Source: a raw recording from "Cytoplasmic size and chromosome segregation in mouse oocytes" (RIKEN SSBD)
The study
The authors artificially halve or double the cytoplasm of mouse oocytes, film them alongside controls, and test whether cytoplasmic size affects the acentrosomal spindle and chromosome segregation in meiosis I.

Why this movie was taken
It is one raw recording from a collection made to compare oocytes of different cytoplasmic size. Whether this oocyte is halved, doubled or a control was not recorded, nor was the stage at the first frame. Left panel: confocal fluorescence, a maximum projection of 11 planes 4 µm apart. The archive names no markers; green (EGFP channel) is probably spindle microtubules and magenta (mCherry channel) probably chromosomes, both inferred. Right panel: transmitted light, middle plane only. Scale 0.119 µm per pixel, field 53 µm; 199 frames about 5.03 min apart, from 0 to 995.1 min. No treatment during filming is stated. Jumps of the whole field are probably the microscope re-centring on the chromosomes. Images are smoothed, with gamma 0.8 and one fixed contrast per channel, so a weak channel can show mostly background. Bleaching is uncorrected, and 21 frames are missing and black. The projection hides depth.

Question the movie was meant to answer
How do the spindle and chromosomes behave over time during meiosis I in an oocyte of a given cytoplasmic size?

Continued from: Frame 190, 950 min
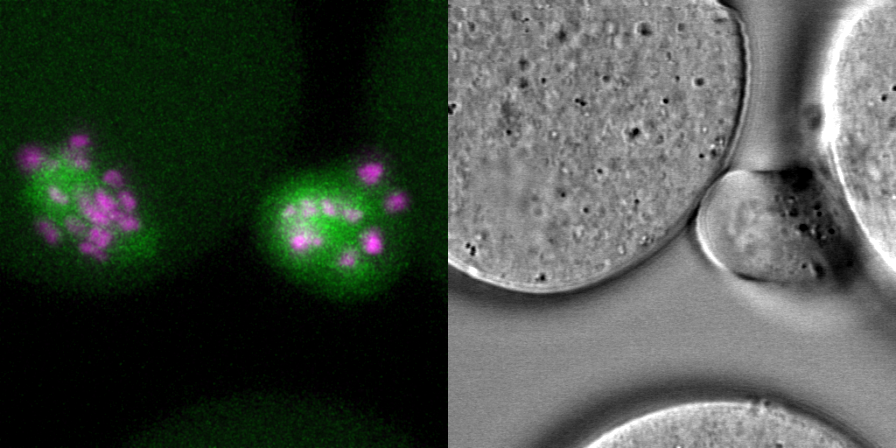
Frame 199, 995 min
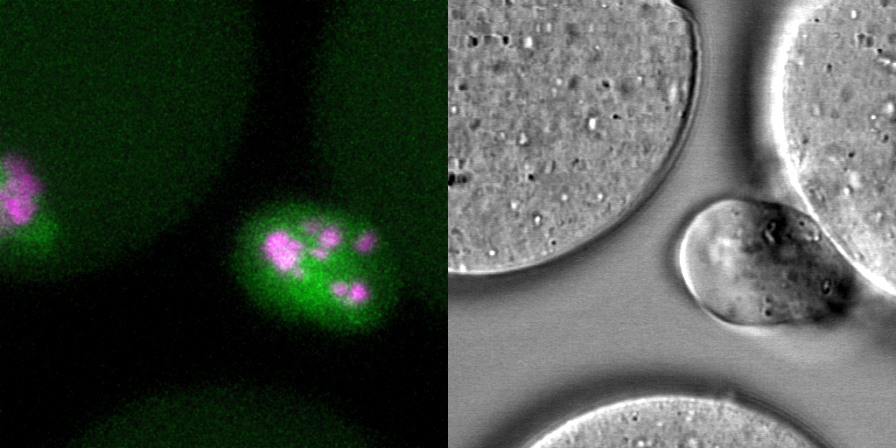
The polar body gathers many of its chromosomes into clumps, while its own oocyte's meiosis II stays out of view. On the side facing the neighbouring oocyte, separate chromosomes persist to 965–975 min, then merge into one large cluster by 980–995 min, while others pair up. Disorganized microtubules or chromosome stickiness could draw them together, though rolling adds overlap. No bipolar spindle appears.

A gap now separates the polar body from the neighbouring oocyte in the transmitted-light plane, but the polar body still abuts the oocyte that extruded it. The gap therefore says nothing about abscission, which remains unproven. The small round body at 955 min lacks visible chromatin, suggesting a shed cytoplasmic bleb or furrow debris.

The neighbouring oocyte still shows no demonstrated metaphase plate. At 980–990 min its chromosomes flank the elongated spindle, with several near its deep end; slow congression or an obliquely viewed belt fits. By 995 min most of that assembly lies outside the field, so the denser visible group does not prove alignment. No anaphase is seen in it. For this oocyte, neither metaphase II alignment nor the arrest that should follow is shown by the end of the movie.

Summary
The oocyte builds a spindle without centrosomes, aligns 20 bivalents, then discards one set of homologues in a small polar body. At 0 min the nucleus and nucleolus were intact; both had gone by 20 min. The probable microtubule marker rose around clumped chromatin from 40 min, and bivalents surrounded a microtubule core by 106–126 min. The spindle became bipolar by 166–191 min and gathered most bivalents into a band by 251 min. It then turned nearly end-on, showing a rosette from 312 to 417 min. One chromosome, probably a bivalent, lay far off the plate at 482–528 min and was back over the spindle by 533 min. Anaphase began between 563 and 568 min, and the sets were about 25 µm apart across a polar body by 583 min. The central spindle narrowed and its visible link broke by 653 min. The oocyte's chromosomes then surrounded new microtubules, which lengthened into a probable early meiosis II spindle by 679–689 min before leaving the field after 724 min; only its edge reappeared, clearly at 819–839 and 885 min. The elongated spindle seen after 900 min belongs to a neighbouring oocyte. The polar body's chromosomes scattered by 739–754 min, then partly clumped by 995 min.

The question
The movie answers this partly. It shows the order of meiosis I clearly: nuclear breakdown (10–20 min), microtubule growth (40–126 min), bipolar alignment (166–251 min), anaphase onset (563–568 min), roughly 9 hours after breakdown, and polar body formation with loss of the central spindle (583–653 min). Alignment was imperfect: bivalents lay off the band at 251 min, a distant one at 482–528 min, and one still about 4–5 µm off the plate at 553–563 min. Segregation accuracy is unproven because overlapping chromosomes in neither set could be counted. Cell size was not recorded; an outline about 57 µm across suggests a halved oocyte, against about 75 µm for a normal-sized oocyte in another recording of the same set. One cell without matched controls cannot show an effect of size.

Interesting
1. A probable bivalent stood about 10–12 µm from the plate at 482–528 min, then returned to the spindle about 35 min before anaphase, and one bivalent was still off the plate just before the sets separated. This could be late attachment correction with a checkpoint that tolerates a rare misaligned bivalent, as reported in mouse oocytes (PMC3898714). I am moderately sure of the return, less of when it left, because spindle tilt may have exposed it. Kinetochore tracking in the original z-stacks with a Mad2 reporter, with and without Mps1 inhibition, would test this.

2. The polar body's chromosomes stayed condensed but scattered without a bipolar spindle, while the oocyte's set organized around microtubules. The polar body of the normal-sized oocyte in the other recording also kept scattered condensed chromosomes, so this is probably not a consequence of small size. The polar body may keep CDK1 active yet lack spindle-building factors, or be degenerating. CDK1 activity, MTOC and viability markers would help.

3. Microtubules stayed beside the oocyte's chromosomes as the central spindle broke at 653 min, and a lengthening mass with two opposite ends was present by 679–689 min. The meiosis I half-spindle may seed the next spindle. Confidence is low; photoconverting tubulin in late anaphase could separate inherited from newly built microtubules, and tagged MTOC proteins could show pole inheritance.

